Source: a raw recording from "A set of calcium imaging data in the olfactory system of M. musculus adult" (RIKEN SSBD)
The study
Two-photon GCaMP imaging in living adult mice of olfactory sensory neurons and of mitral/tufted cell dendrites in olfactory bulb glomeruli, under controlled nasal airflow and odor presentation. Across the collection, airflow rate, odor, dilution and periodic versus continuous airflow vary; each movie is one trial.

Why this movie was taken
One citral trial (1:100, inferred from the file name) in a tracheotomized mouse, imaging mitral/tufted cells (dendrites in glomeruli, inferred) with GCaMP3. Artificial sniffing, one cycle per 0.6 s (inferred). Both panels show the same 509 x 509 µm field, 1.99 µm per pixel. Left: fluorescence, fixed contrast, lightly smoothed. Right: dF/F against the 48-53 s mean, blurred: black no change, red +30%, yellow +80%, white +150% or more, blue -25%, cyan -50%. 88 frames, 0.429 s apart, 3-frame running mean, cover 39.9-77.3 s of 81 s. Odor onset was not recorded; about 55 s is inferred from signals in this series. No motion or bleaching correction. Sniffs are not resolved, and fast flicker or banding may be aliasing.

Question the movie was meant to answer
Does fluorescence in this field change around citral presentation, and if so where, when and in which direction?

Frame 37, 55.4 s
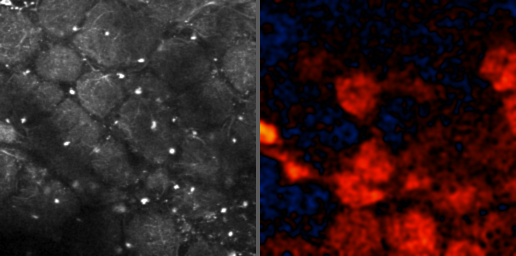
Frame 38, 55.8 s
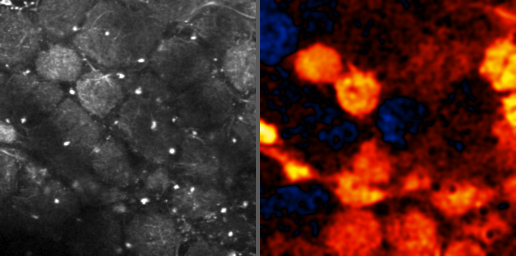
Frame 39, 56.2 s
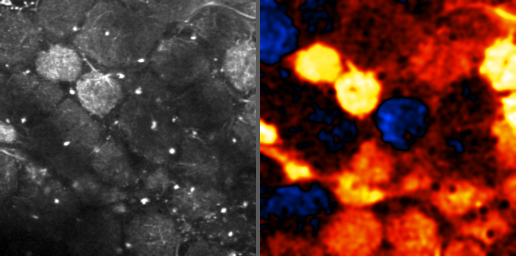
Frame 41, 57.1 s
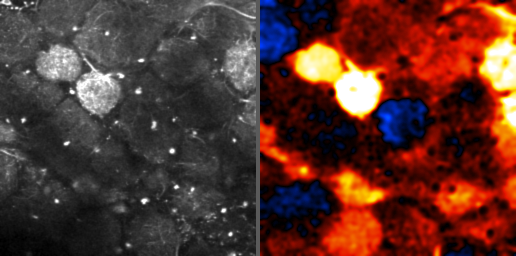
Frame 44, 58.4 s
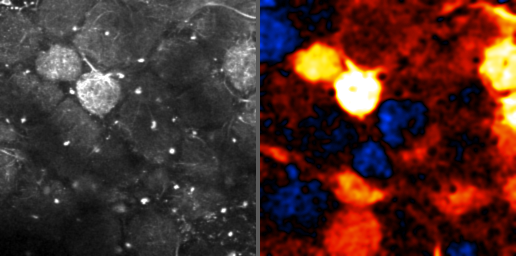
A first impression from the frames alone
Fast-rising glomeruli tend to be the transient ones. Frames: at 55.4 s the left-edge glomerulus leads, and the right-hand member of the bottom pair exceeds its bottom-central neighbour. By 56.2-57.1 s the order of that bottom pair has reversed, and by 58.4 s the early leaders have lost most or all of their gain. The slower lower central-left and bottom-central tufts keep theirs. The right-edge pair, fast but longer lasting, is a partial exception. Inference: strong early drive could bring faster receptor adaptation or faster recruitment of presynaptic and interneuron inhibition, so onset speed and duration may be linked rather than independent.

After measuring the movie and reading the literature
Apparent fast-transient link may reflect image timing
After the smell arrived, some odour-processing spots in a mouse's brain went quiet within about three seconds while others stayed active for about twelve, but one slow, averaged recording cannot show whether the spots that quit early were also the ones that started fastest.

The decisive test, repeated unaveraged trials over dilutions, could not be run. The only data are one trial with 0.43 s frames, each displayed frame averaging three.

What is seen is a clear split. Of 15 territories that brightened, 6 were transient, 8 sustained and 1 intermediate. The four transient ones named by the first reader were near or below baseline by 58.4 s, while lower central-left, bottom-central and right-edge lower territories fell only around 66-68 s. This far exceeds noise, and sampled drift is under half a pixel.

What is not established is that the brief ones start faster. After undoing the average (its presence confirmed by noise autocorrelation), 9 of 9 lower-field territories first rise in the same raw frame. There the 6 transients are at 93-100% of their early maximum and the 3 sustained ones at 84, 87 and 100%. Two of three sustained territories are thus slightly behind. Processing can produce such a gap: identical onsets with different decays give first-frame ratios of 0.61 and 0.34 after averaging, against 0.55 and 0.37 in the movie's tiles, and scan simulations give the same direction in raw frames.

The early picture is also ordered by image row, over 459 tiles. An onset during the scan of that frame is the simplest inference, but it is not proven. Top and bottom thirds of three upper glomeruli hardly differ, offset timing does not decide, and two glomeruli on nearby rows differ in start. Real latency differences probably contribute.

The bottom pair starts in opposite orders in the two panels, because one member sits in a dark corner. Its later reversal is real and reflects mainly the rapid fall of the right-hand member.

Several measurements favour the first reader. Removing row leaves partial correlations of -0.67 and -0.64 for normalised rise and -0.56 for right-panel dF/F; left-panel and raw dF/F give -0.33 and -0.30, not significant. Transient tiles have larger raw first-frame dF/F (0.89 against 0.64), and absolute dF in the lower field gives -0.70. Normalised rise is tied to duration by construction; the right-panel result is not explained that way. I therefore say 'cannot tell', with sampling more likely than a real link. Adaptation and inhibition were not tested.

Diverse timing among glomeruli for one odour, and stronger adaptation at higher concentration in strongly responsive ones, is already published (PMC8059884). Nothing new is established here.

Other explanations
A. Real link of early drive with duration (receptor adaptation or fast inhibition), about 20%. For: the partial correlations above, absolute dF in the lower field (-0.70, p=0.04); concentration-dependent adaptation is known. Against: left-panel and raw dF/F show no significant relation; lower central-left is as large in raw frame 38 (1.49) as small lower-left (1.48) yet sustained; the shorter-lived upper-right territory starts late (-0.01), right-edge top on nearby rows early (0.73) and lasts longer. The mechanism was not tested.
B. Real top-to-bottom latency gradient as main cause of the row order, about 15%. For: nearly flat profiles inside UL1, UL2 and RE2; UL1 and right-edge top differ on nearby rows (0.07 and 0.36), so some glomerular latency difference is likely. Offset does not decide it: at frame 65 lower rows have fallen further (0.38, 0.57) than the right edge (0.76, 0.91), as scan or anatomy would predict, but UL1 near the top also fell early (0.25).
C. Sniff-phase aliasing of first-frame amplitude: possible contributor (0.6 s sniff, 0.43 s frame), not separable.
D. Motion or saturation: unlikely (sampled drift below half a pixel; at most 1.9% of ROI pixels near maximum at peak in the left panel). The right panel does clip at 150%.

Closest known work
Nearest, PMC8059884 (opened): glutamate and calcium imaging on mitral/tufted dendrites. Same: glomeruli responding to one odour differ in latency and duration, with transient, prolonged, facilitating and suppressive patterns; higher concentration gives stronger adaptation in strongly responsive glomeruli. Differs: many trials and odours, inhalation-triggered; the passages read give no onset-slope/duration correlation. Left as new here: nothing established, only the untested slope-duration question.
PMC6597857 (opened): mitral/tufted calcium, artificial inhalation, 15.5 Hz; diverse latencies, rise times and durations. Differs: inhalation-triggered averages, other indicators.
PMC6768483 (opened): sensory-neuron glomerular dynamics; no slope-duration link in the passages read.
PMC4585128, PMC6397951, PMC8578712 and PMC7073388: abstract openings only; habituation, onset latency or temporal diversity.

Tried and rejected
Whole-field correlations with persistence (left-panel fraction rho -0.57, p=0.03; right-panel frame 37 -0.57, p=0.02): I first dismissed these as row effects. That was wrong: they survive removal of row and row is unrelated to persistence (rho -0.16, p=0.56). The fraction is instead discounted because duration alone changes it. Within-glomerulus scan test: inconclusive to unfavourable. Offset timing: not discriminating. Absolute dF: confounded by the dark lower-left corner. About fifteen correlation tests, none corrected. Right-panel decoding used approximate colour nodes; bottom-pair order is used only as ordering. Undoing the mean beyond the first few raw frames is unreliable. ROIs were placed by hand.

